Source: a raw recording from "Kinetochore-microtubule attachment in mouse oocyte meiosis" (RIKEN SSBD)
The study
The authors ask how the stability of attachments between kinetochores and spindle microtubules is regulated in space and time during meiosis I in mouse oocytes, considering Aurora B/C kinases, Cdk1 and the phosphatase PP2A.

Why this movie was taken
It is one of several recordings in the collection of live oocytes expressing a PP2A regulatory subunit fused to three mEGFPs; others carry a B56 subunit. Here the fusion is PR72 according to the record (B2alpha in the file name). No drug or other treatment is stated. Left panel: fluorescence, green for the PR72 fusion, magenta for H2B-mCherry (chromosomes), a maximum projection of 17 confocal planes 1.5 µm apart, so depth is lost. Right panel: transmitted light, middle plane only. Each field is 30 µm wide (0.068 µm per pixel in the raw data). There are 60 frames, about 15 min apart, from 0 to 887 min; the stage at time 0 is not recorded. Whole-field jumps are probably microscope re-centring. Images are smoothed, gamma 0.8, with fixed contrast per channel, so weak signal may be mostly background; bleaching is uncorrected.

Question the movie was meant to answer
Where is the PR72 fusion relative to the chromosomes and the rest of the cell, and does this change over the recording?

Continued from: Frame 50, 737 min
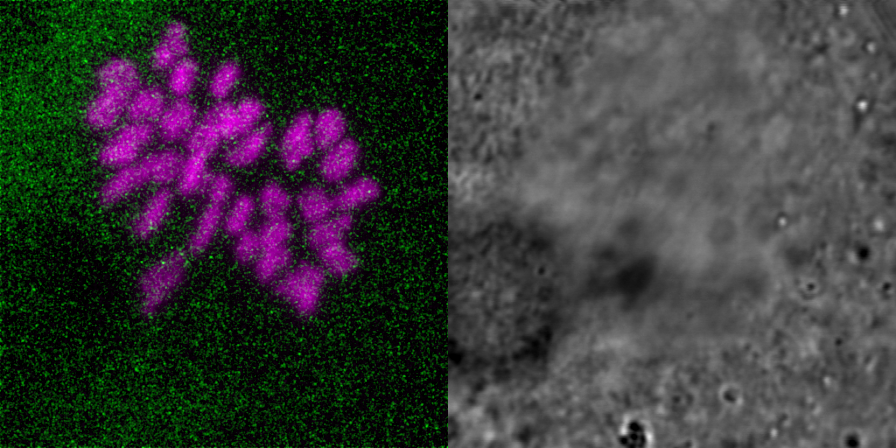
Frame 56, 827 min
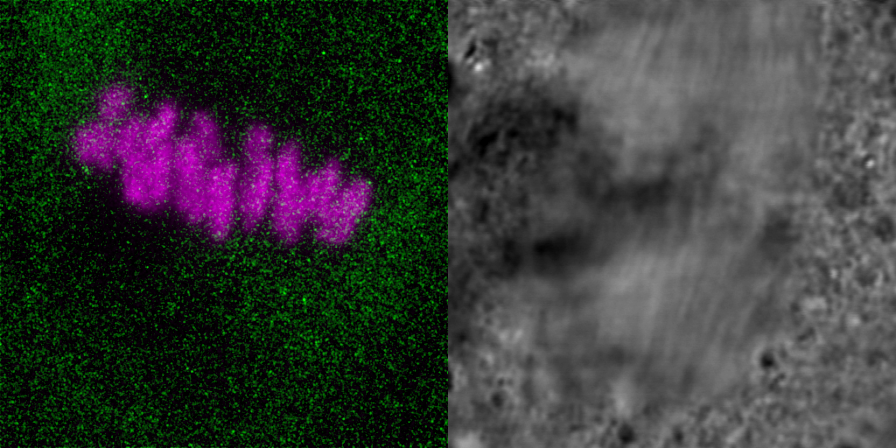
The oocyte has drawn its chromosomes into a metaphase-like plate, the tightest alignment so far in this movie. The chromosomes' spread along the spindle axis fell from about 16 µm at 752 min, unevenly, to about 12 µm at 812 min and about 9 µm at 827 min, while the plate stayed about 20 µm wide. Balanced pull on oppositely attached kinetochores probably drives this. The partly open, oval arrangement at 782 min suggests a tilted plate, so turning edge-on may explain part of the narrowing.

Spindle fibres now run clearly through the plate and beyond both faces, spanning more than 20 µm. From 752 to 767 min well over 30 bodies were still countable before overlap hid them, so the plate probably holds both dyad sets on one spindle, as expected if cytokinesis failed after anaphase I and the cell went straight on to metaphase II. In other work, mouse oocytes enter meiosis II without an intervening interphase and reassemble a bipolar spindle at once (PMC4418673). No second anaphase is visible.

The PR72 fusion is about a third weaker at the plate than in cytoplasm a few micrometres away, yet the contrast differs between its two sides, and the dark inclusion accounts for some of it, so exclusion is at most partial. Even with chromosomes aligned, no paired kinetochore-like spots appear.

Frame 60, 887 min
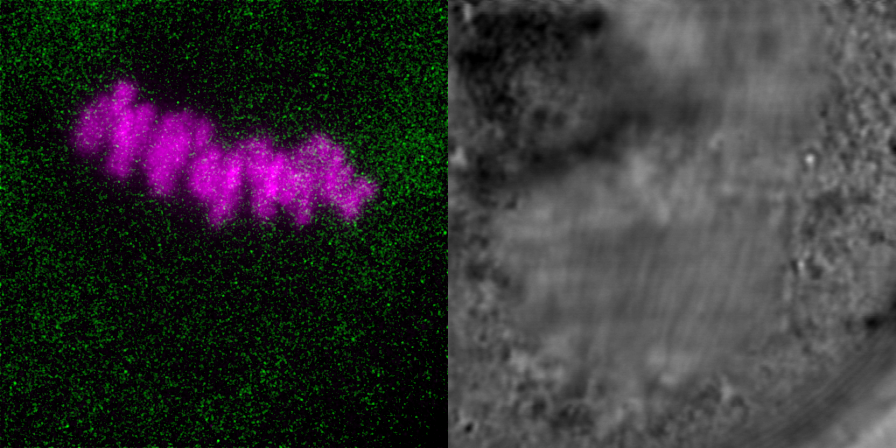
The oocyte is holding its chromosomes in a metaphase plate, without visible anaphase over these 60 min. Individual bodies shift, but the plate stays about 20 µm wide and roughly 7–9 µm deep apart from a brief thickening at 842 min, so its steadiness through slight changes of view makes real alignment more likely than a chance edge-on view. Elongated bodies up to about 5 µm lie along the spindle fibres. Because about twice the bivalent number of bodies fed into this plate, it is probably a metaphase II arrest holding both dyad sets; a prolonged metaphase I is now unlikely. Overlap prevents a count in the plate itself.

The cortex gradually comes into view about 8–10 µm from the nearer end of the plate, with granular cytoplasm still between it and the spindle. This could be actin-driven spindle migration, or oocyte rolling.

The PR72 fusion stays diffuse, dimmer around the plate than in flanking cytoplasm. Overall, it was largely nuclear-excluded during arrest, then cytoplasmic with probable partial spindle exclusion, and never visibly concentrated at kinetochores, though noise could hide weak recruitment.

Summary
Meiosis I requires spindle microtubules to capture homologous kinetochores and correct their attachments before homologues separate. Other work shows Aurora B/C destabilising attachments and PP2A opposing this. The oocyte began in prophase arrest (0 min), with chromatin around its nucleolus. It broke down its germinal vesicle by about 30–45 min and resolved its chromosomes into bivalents by 90 min. Bivalents then stretched along a shared axis, probably under spindle tension (165–195 min), and congressed into a broad band (241–421 min). The spindle probably turned end-on at 466 min, when 20 bodies were countable, and tilted back by 481 min. Anaphase I probably began by 496 min, when smaller bodies carried about 60% of the H2B signal, and one set was packed into a compact mass at 511 min. After leaving view, about 20 bodies reappeared in a 28 µm lobe resembling a large polar body (646–692 min). At 722 min a second group lay against them, making about 40 bodies. They mixed on one spindle and formed a plate at 827 min, still held at 887 min. The likeliest account is anaphase I with failed or reversed cytokinesis, then a metaphase II plate holding both dyad sets. The furrow's regression was not seen.

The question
The movie answers this largely. At 0 min the PR72 fusion filled the cytoplasm and was weak over the nucleus, so the envelope largely kept it out. By 45 min, after envelope breakdown, it reached the chromosomes but remained diffuse. From about 195 min it was some 15–20% weaker around the chromosomes than in nearby cytoplasm, at 466 min less than half as strong over the end-on spindle, and it was again dimmer at the late plate. This suggests partial exclusion from the spindle; depth, thinner cytoplasm and an inclusion may contribute. No paired kinetochore-like spots appeared, even on stretched or aligned chromosomes, and none on the compact anaphase set. Noise, projection and possible bleaching could hide weak recruitment. Whether the fusion assembles into functional PP2A remains unanswered.

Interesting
1. About 40 bodies entered one plate about 13 h after envelope breakdown. Another PR72 oocyte of the collection kept only one set of about 20 after anaphase. Failed cytokinesis, perhaps from light stress, fusion expression or a poorly placed furrow, would explain this; sister separation is less likely. Confidence that homologues separated is high, in the cause low. Chromosome spreads, a membrane marker with whole-oocyte imaging, and uninjected and unilluminated controls would discriminate.

2. PR72 signal dips over the spindle here and in three other PR72 oocytes, whereas in two B56 oocytes it is level or higher at the chromosomes. PR72 may lack a spindle or chromosome binding partner that B56 has, or differ in expression. Confidence in the contrast is moderate; matched expression and single-plane imaging with a free mEGFP control would test it.

3. At 466 min smaller chromosome profiles tended to lie inside the disc and larger ones outside. Forces acting across the spindle, as the long-range repulsion reported between chromosomes in mouse oocyte spindles (PMC11423871), or crowding may sort bivalents, although tilt changes apparent size. Confidence is low; three-dimensional tracking with chromosome-specific labels in many oocytes would test it.

